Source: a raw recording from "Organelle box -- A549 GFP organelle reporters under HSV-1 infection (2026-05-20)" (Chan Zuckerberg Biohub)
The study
Live human A549 lung adenocarcinoma cells, each well carrying one GFP-tagged organelle marker, were left uninfected or infected with mCherry-tagged herpes simplex virus 1 (HSV-1) at MOI 3 and filmed on a spinning-disk confocal. The collection allows organelles to be compared with and without infection.

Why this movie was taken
It is one of 9 uninfected control fields from well D3 for the COG8 marker; 16 infected fields come from well C3. No virus was added here. Four panels show the same field: top left, COG8-GFP (Golgi apparatus), a maximum projection that may not span the whole cell depth; top right, label-free phase computed from brightfield, one plane; bottom left, the viral mCherry channel, one plane; bottom right, Hoechst (DNA), one plane. There are 8 frames, 3 h apart, from 0 to 21 h after virus was added to the infected wells; 0.349 µm per pixel. Contrast is fixed, with gamma 0.7 for fluorescence; the brightest parts can saturate. Bleaching, drift and focus are uncorrected. Cells may move, divide or detach unseen between frames. Fields of one well may overlap and are not independent replicates. The field was not chosen for what it shows.

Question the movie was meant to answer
Without virus, do the COG8-GFP signal, the cells, their nuclei and the mCherry channel change over 21 h, and if so, how?

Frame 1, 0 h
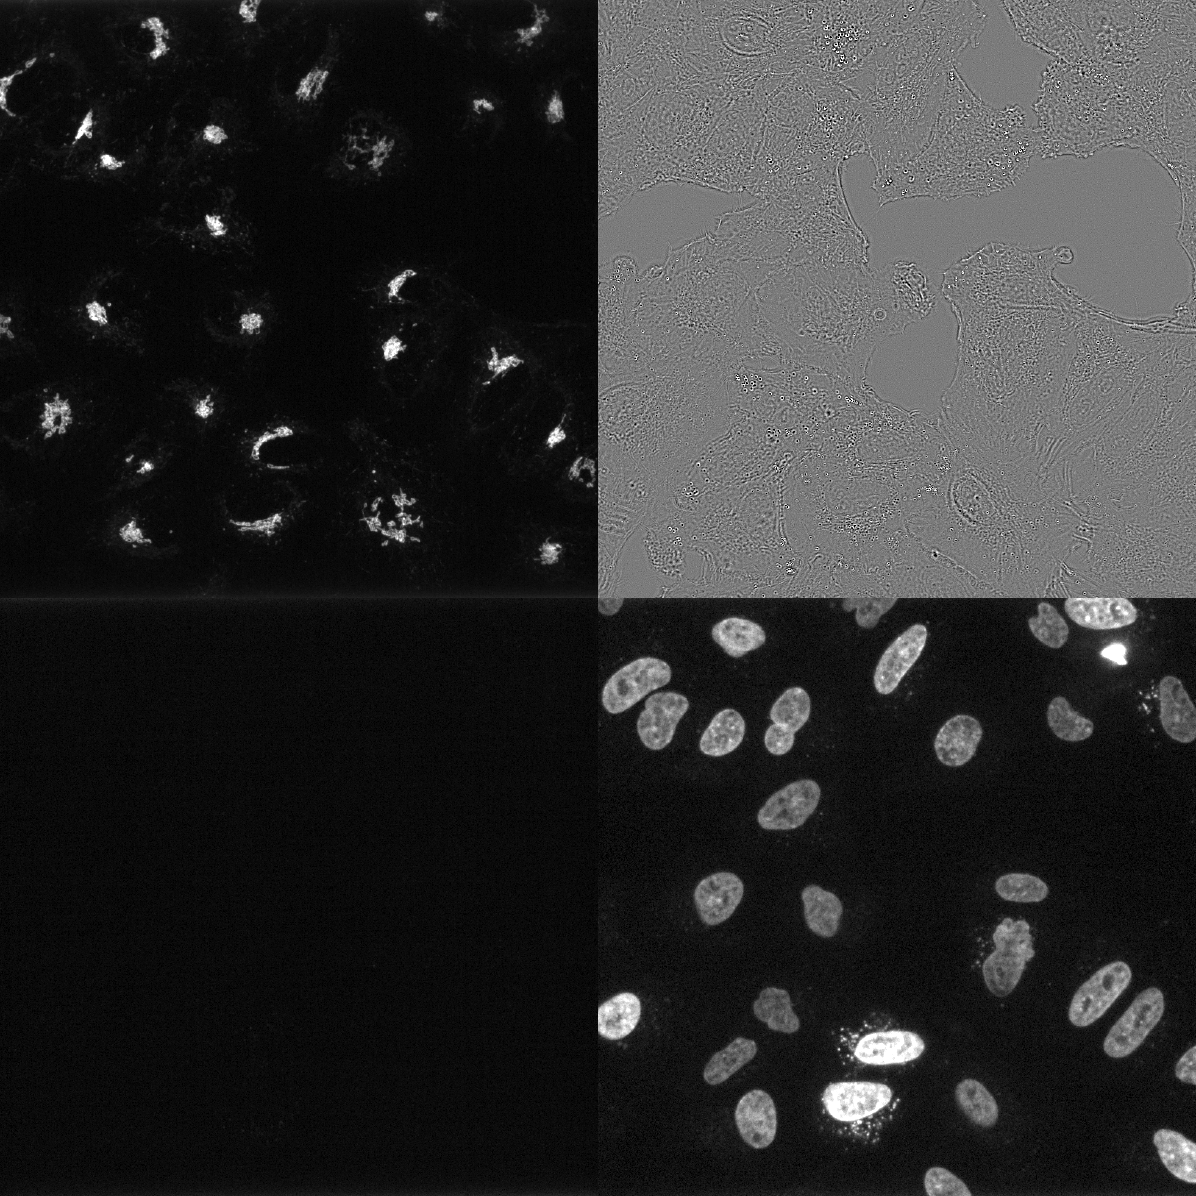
These A549 cells form an adherent epithelial sheet, and each carries GFP on COG8, a subunit of the eight-part COG complex. From other work, COG tethers vesicles recycling within the Golgi, returning glycosylation enzymes to their proper cisternae; microtubules and dynein normally gather the stacks into a ribbon beside the nucleus. This uninfected field tests how much that organisation, and the cells and nuclei, drift over 21 h without HSV-1, whose infection can disperse the Golgi.

At the start, most cells hold COG8 in one compact juxtanuclear patch, with only faint puncta beyond, as expected of intact ribbons. In two neighbouring cells the Golgi curves around strongly Hoechst-stained nuclei. Two others have a looser network overlying the nucleus, so Golgi shape varies without virus; the projection may flatten ribbons lying above or below the nucleus. The cells are well spread, with thin margins bordering open gaps they could still grow or migrate into. Nearly all nuclei look interphase, with dark nucleoli, though some are lobed. One small, intensely stained body is probably condensed chromatin from a dying cell. Hoechst puncta around several nuclei may be dye trapped in lysosomes or mitochondrial DNA. The mCherry channel shows no cellular signal, consistent with no virus.

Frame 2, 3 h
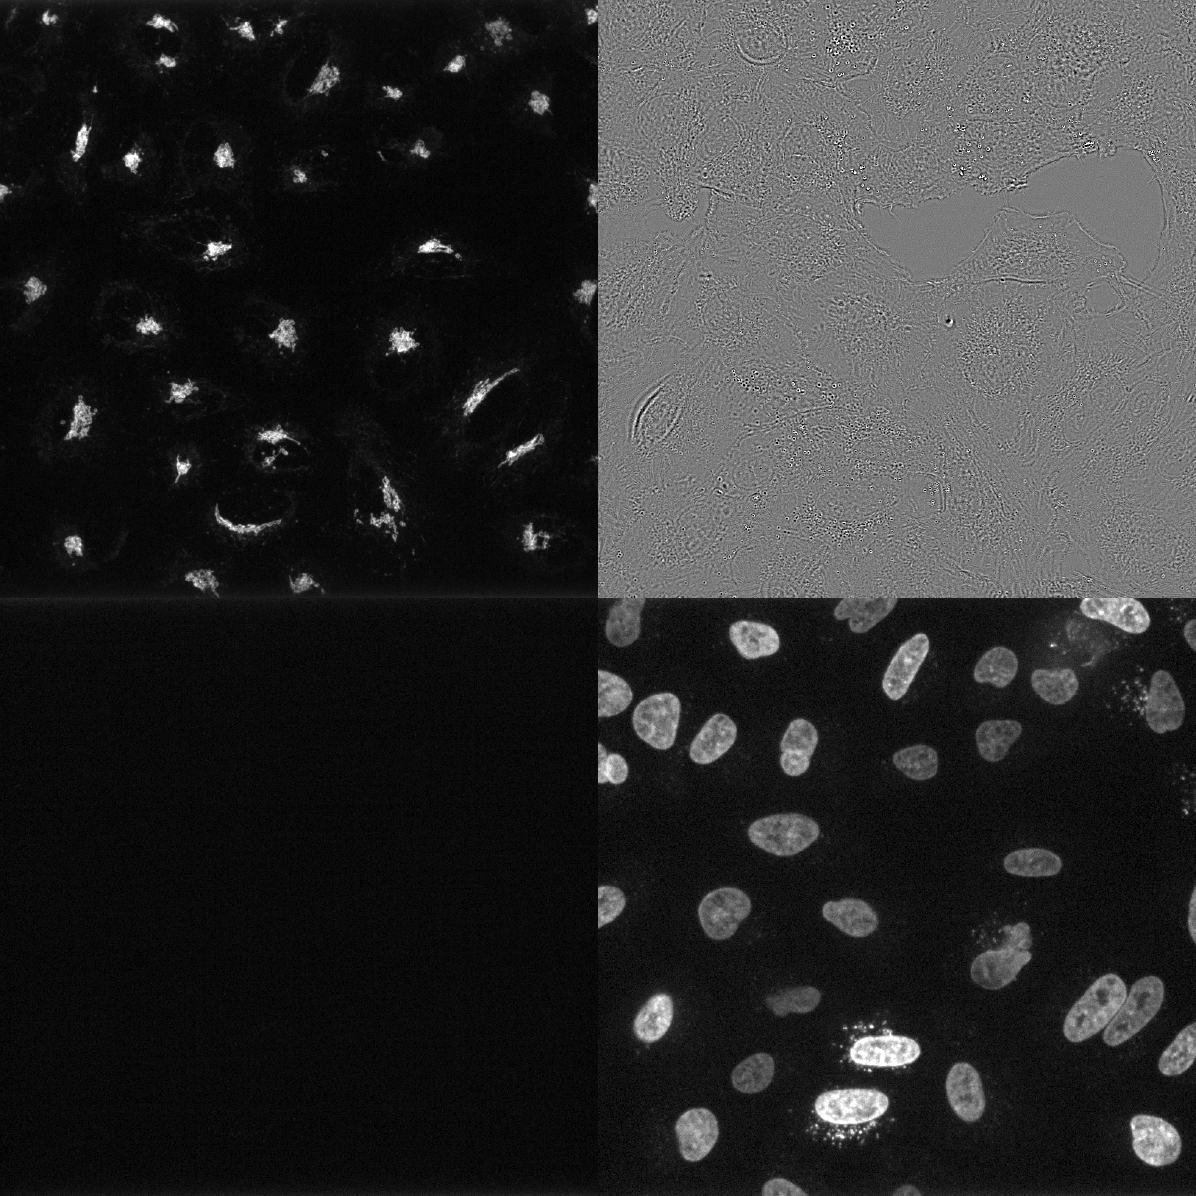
The cells are closing the sheet by spreading and migrating: thin margins have advanced within 3 h, so several gaps are filled and only one large opening, now smaller, remains. A cell crawling into that opening has its Golgi on the gap-facing side of its nucleus. In other migrating cells, that position helps direct secretion toward the leading edge.

Golgi remodelling is reversible here. The upper cell's loose COG8 network is gone; near its former position lie two smallish, similar nuclei, each with a compact Golgi. It may have divided unseen, its network reflecting the ribbon unlinking that precedes mitosis, although migrating neighbours could also explain the pair. The lower network has gathered into a more elongated cluster beside a single nucleus, so looseness need not mean division. One formerly curved Golgi now has fragments over its nucleus.

The intensely condensed body is gone, leaving blurred, weak Hoechst material nearby, probably dying-cell remains. mCherry stays at background.

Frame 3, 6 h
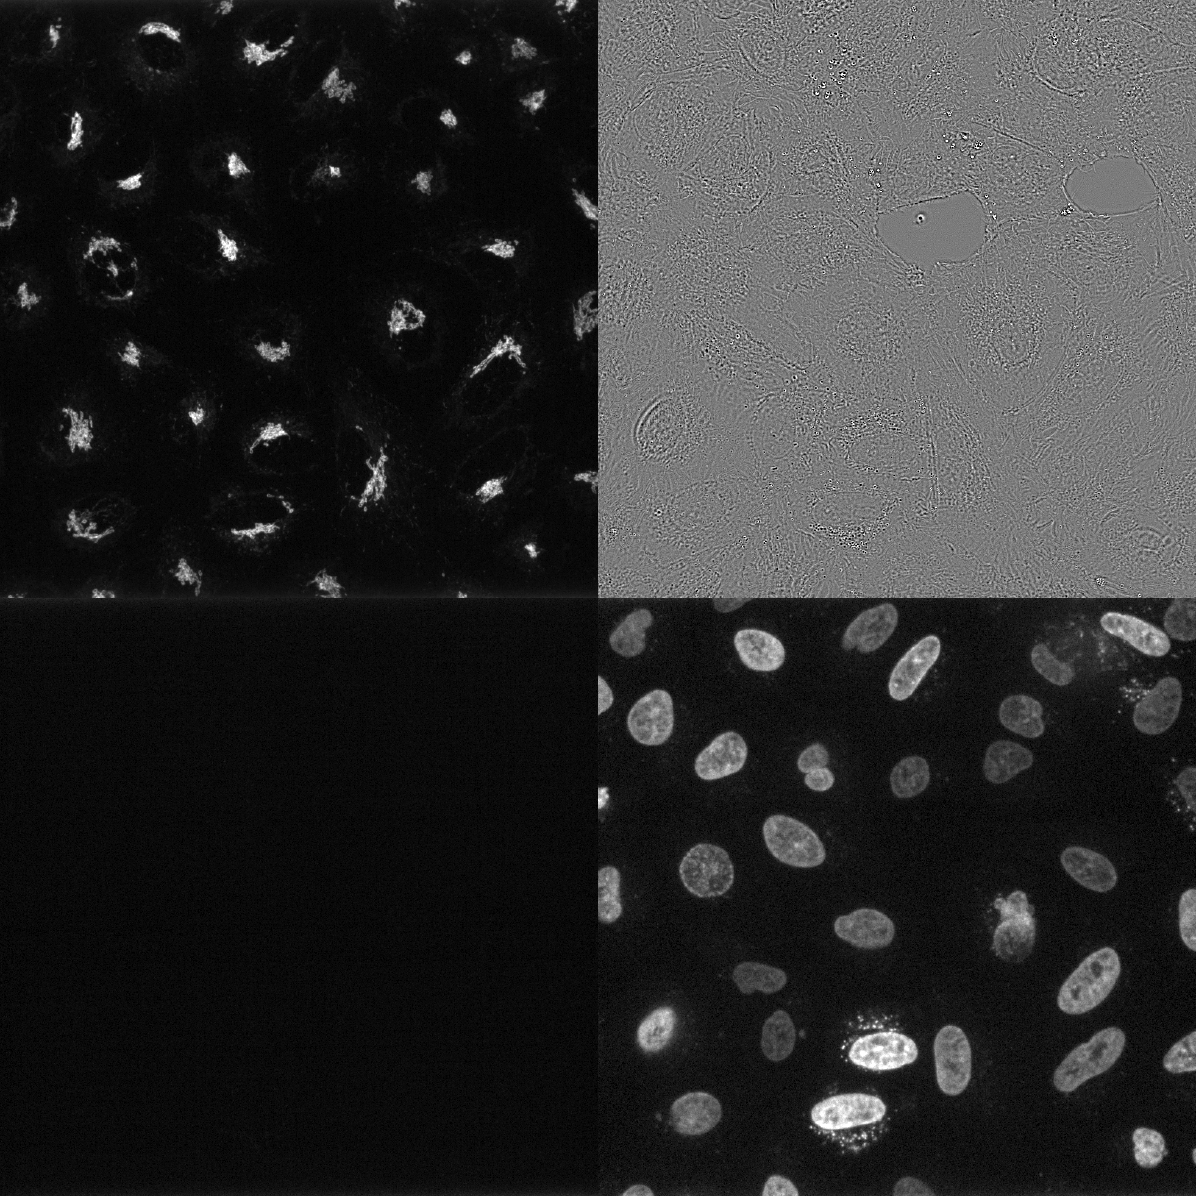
One cell is probably preparing to divide. Its nucleus, left of centre, has rounded and its chromatin has become finely granular, while its formerly compact COG8 patch now rings the nucleus in clusters. This fits ribbon unlinking in late G2 or early prophase, which in other cells is required for mitotic entry (PMC9263219). It also gives the earlier network interpretation better support, though without proof until daughters appear. Elsewhere, Golgi loosen or curve around nuclei lacking that chromatin texture, including cells near the top, lower left and bottom edge. These cells could be in G2, when the ribbon unlinks before chromosomes visibly condense, or simply remodelling in interphase, so Golgi shape alone cannot tell the stage. The lower elongated cluster has become more continuous.

The sheet keeps closing its opening: cells have advanced and met across it, leaving two smaller, smooth-edged gaps. Continued crawling probably drives this, perhaps with contractile tension along the margins.

In the upper half, a lobed nucleus has narrowed further at its waist, but its single compact Golgi argues against ordinary cytokinesis. mCherry remains at background.

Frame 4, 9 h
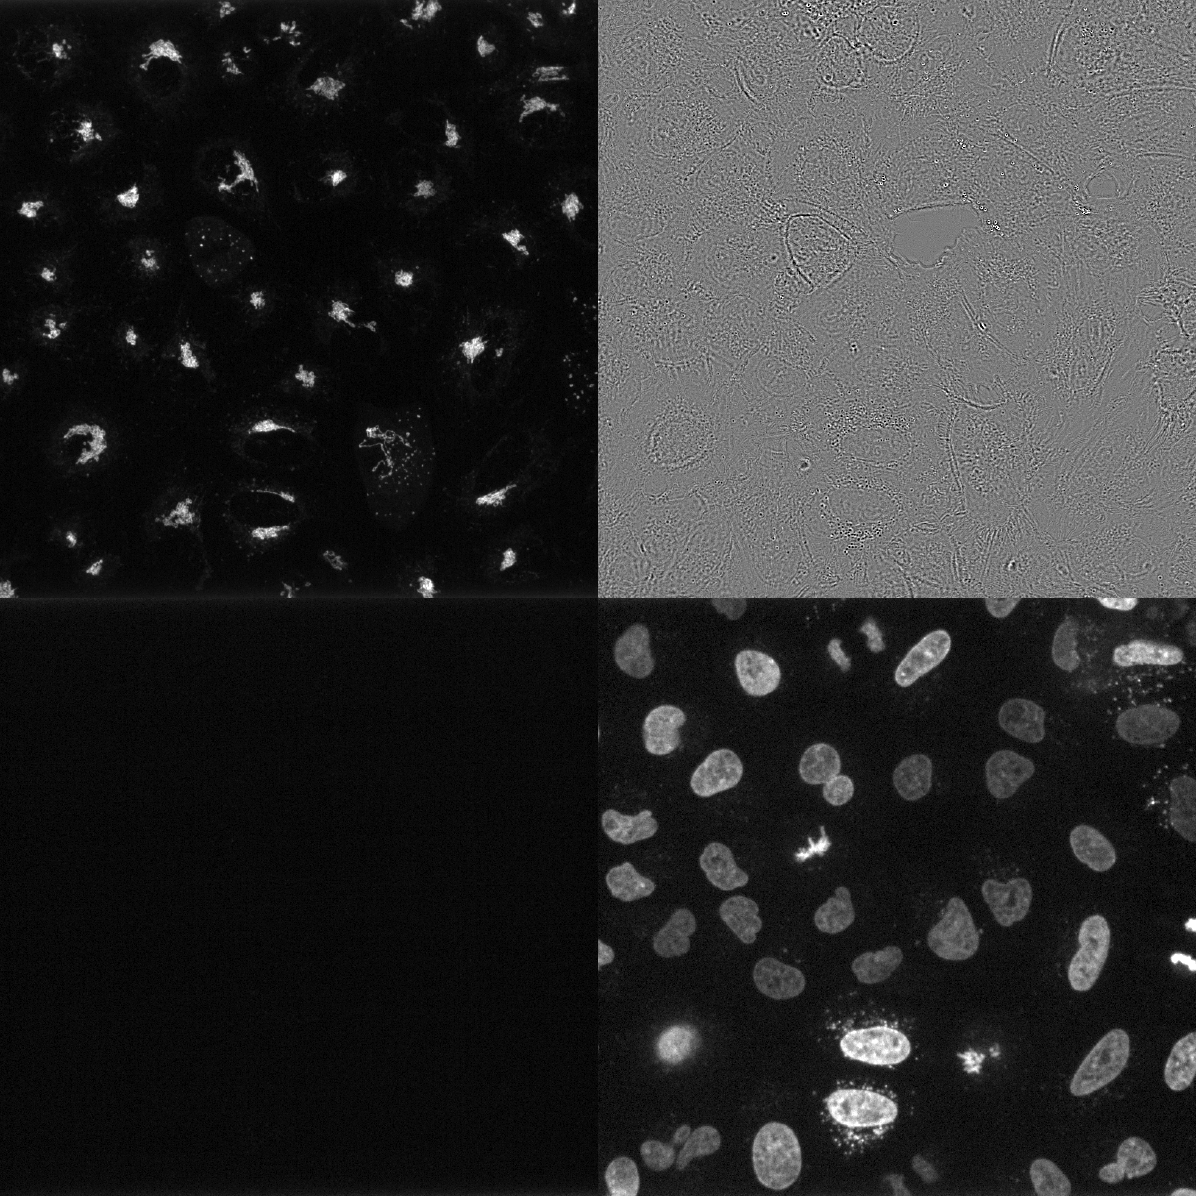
A burst of division is under way: about 40 nuclei at 6 h have become about 50, and the Golgi stages match it. Beside the sheet's main opening, a cell that held a compact COG8 patch at 6 h has condensed its chromosomes into an irregular plate and scattered COG8 as puncta through a faint cytoplasmic haze. The lower elongated Golgi has become threads and puncta around unaligned chromosomes, probably prometaphase. In other cells, CDK1 and PLK1 drive this disassembly so Golgi membrane can be shared between daughters. Near the top, two separated chromosome masses in late anaphase or telophase each have COG8 clusters nearby, suggesting reassembly has begun. Another dividing cell lies at the right edge.

Two further cells have probably divided unseen: at lower left a lobed pair with a small extra nucleus, and at the bottom edge a small pair, each main nucleus with its own COG8 cluster. These two cells and the top one had loosened or spread Golgi over smooth chromatin at 6 h, so that loosening probably was premitotic. Where the granular nucleus sat, small nuclei with compact Golgi now lie, probably including its daughters, so a ribbon can disperse and re-form within 3 h.

The waisted nucleus now looks like two unequal, touching bodies with one loosened Golgi, so cytokinesis remains unsupported. Cell spreading nearly closes one gap and shrinks the other; mCherry stays at background. COG8 dispersal therefore occurs without virus.

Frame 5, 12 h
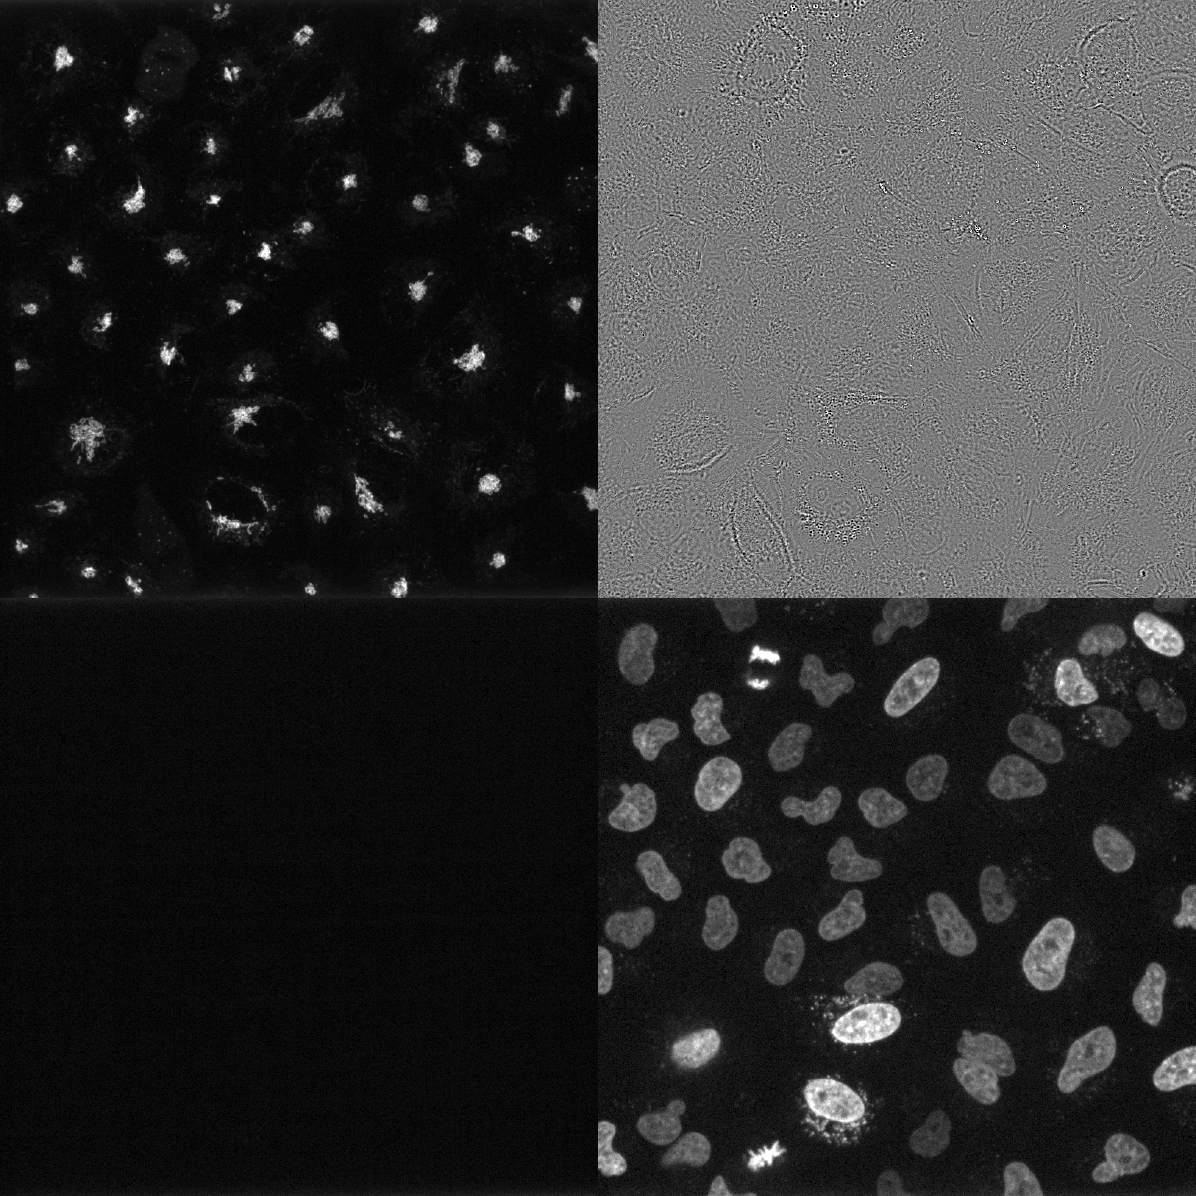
Division and spreading have together closed the sheet: cells now cover the main opening left at 9 h, and the field holds more, closer-packed nuclei.

The earlier mitoses are completing. Where the lower prometaphase cell lay, two interphase nuclei touch, with COG8 clusters on opposite sides, probably daughters whose ribbons are still gathering. Near the right edge and top, likely daughters already hold compact Golgi. New cells have entered mitosis: near the upper left, a round nucleus with an arched Golgi at 9 h has given way to two anaphase chromosome sets, and at the bottom a large interphase nucleus has been replaced by an irregular chromosome plate. Both have lost their COG8 patches to dim haze and sparse puncta, consistent with mitotic vesiculation. A third, at the right edge, is probably mitotic too: the cell has rounded up, a small blurred Hoechst clump replaces its interphase nucleus, and its compact COG8 patch has become scattered puncta. The rounded cell's chromosomes may lie mostly outside the imaged plane, so death is not excluded.

One strongly Hoechst-stained cell encircles its uncondensed nucleus with Golgi, reinforcing that loosening alone is not mitosis. mCherry stays at background.

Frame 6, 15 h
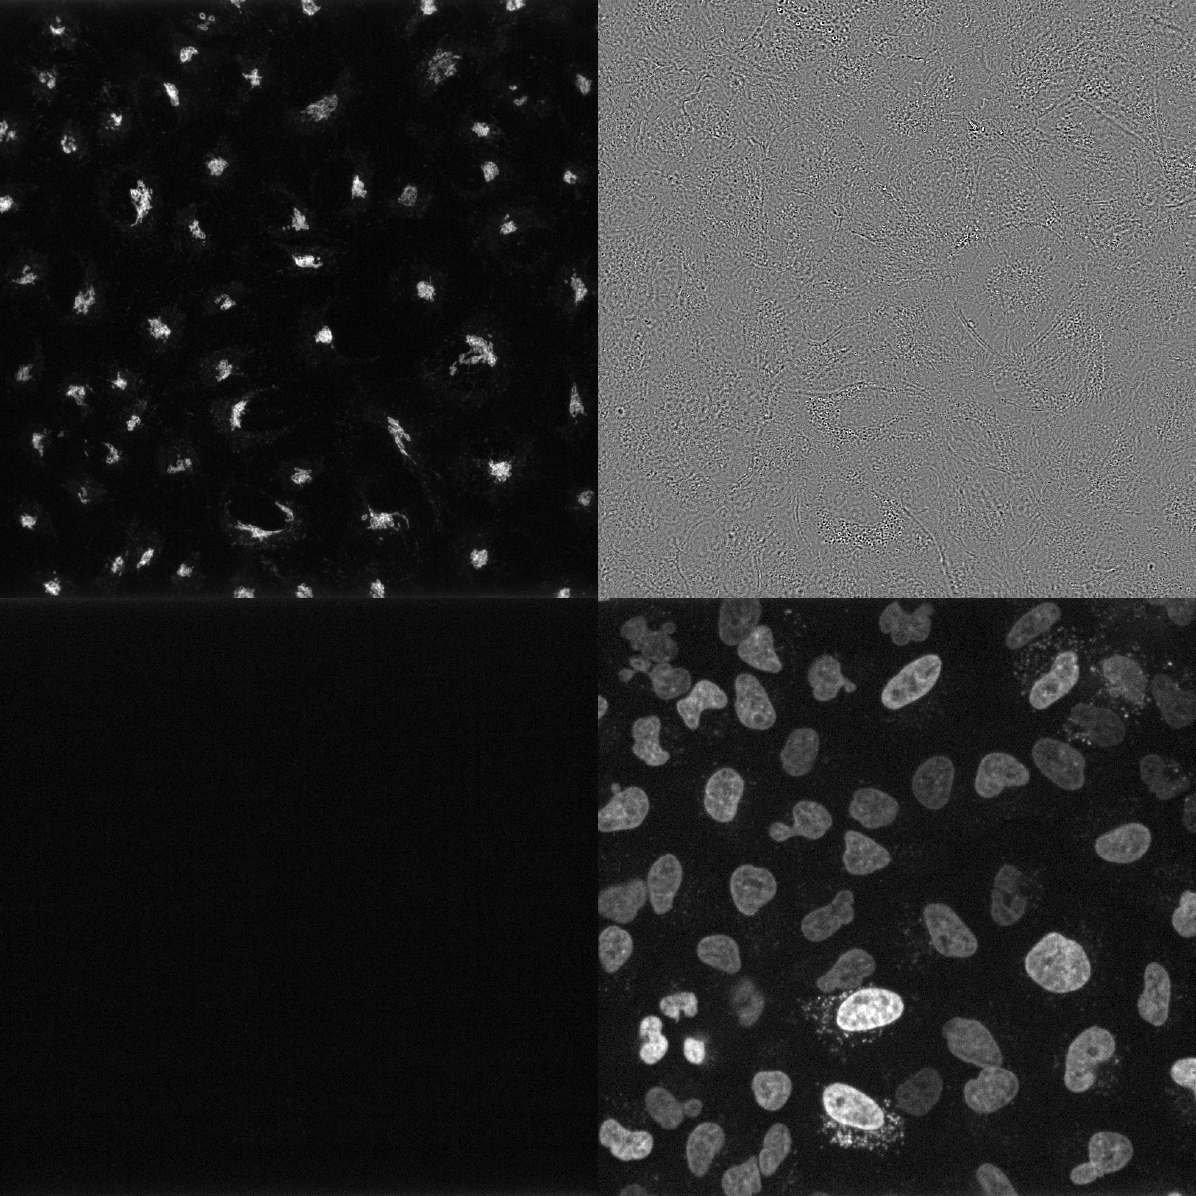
Mitosis is resolving into interphase, and the Golgi re-forms with it. The upper-left anaphase and the bottom metaphase cell have each given way to closely placed interphase nuclei with compact COG8 patches nearby, probably their daughters, with ribbons regathered within 3 h. The rounded right-edge cell likewise gives way to dim interphase nuclei, the fully visible one with a compact patch, so it probably divided rather than died. No chromosome plate or anaphase remains.

Some divisions look faulty. In the upper-left corner, one nucleus with a compact Golgi has become two multilobed nuclei with small satellites and two separate COG8 clusters, suggesting lagging chromosomes formed micronuclei. The lower-left cell that had a blurred, bright nucleus and a broad, loosened Golgi is replaced by three small, bright nuclei, each with its own small COG8 cluster. The largest is two-lobed and holds about as much Hoechst as the other two together. This suggests an unequal three-way division, which in other cells can follow extra centrosomes; the separate Golgi argue against simple apoptotic fragmentation, though neither mitosis nor parentage was seen.

To the right, a large nucleus has become rounder while its Golgi loosened and spread, possibly late G2. The encircling Golgi has opened into a horseshoe beside an undivided nucleus, again showing reversible remodelling. The sheet stays closed and mCherry stays at background.

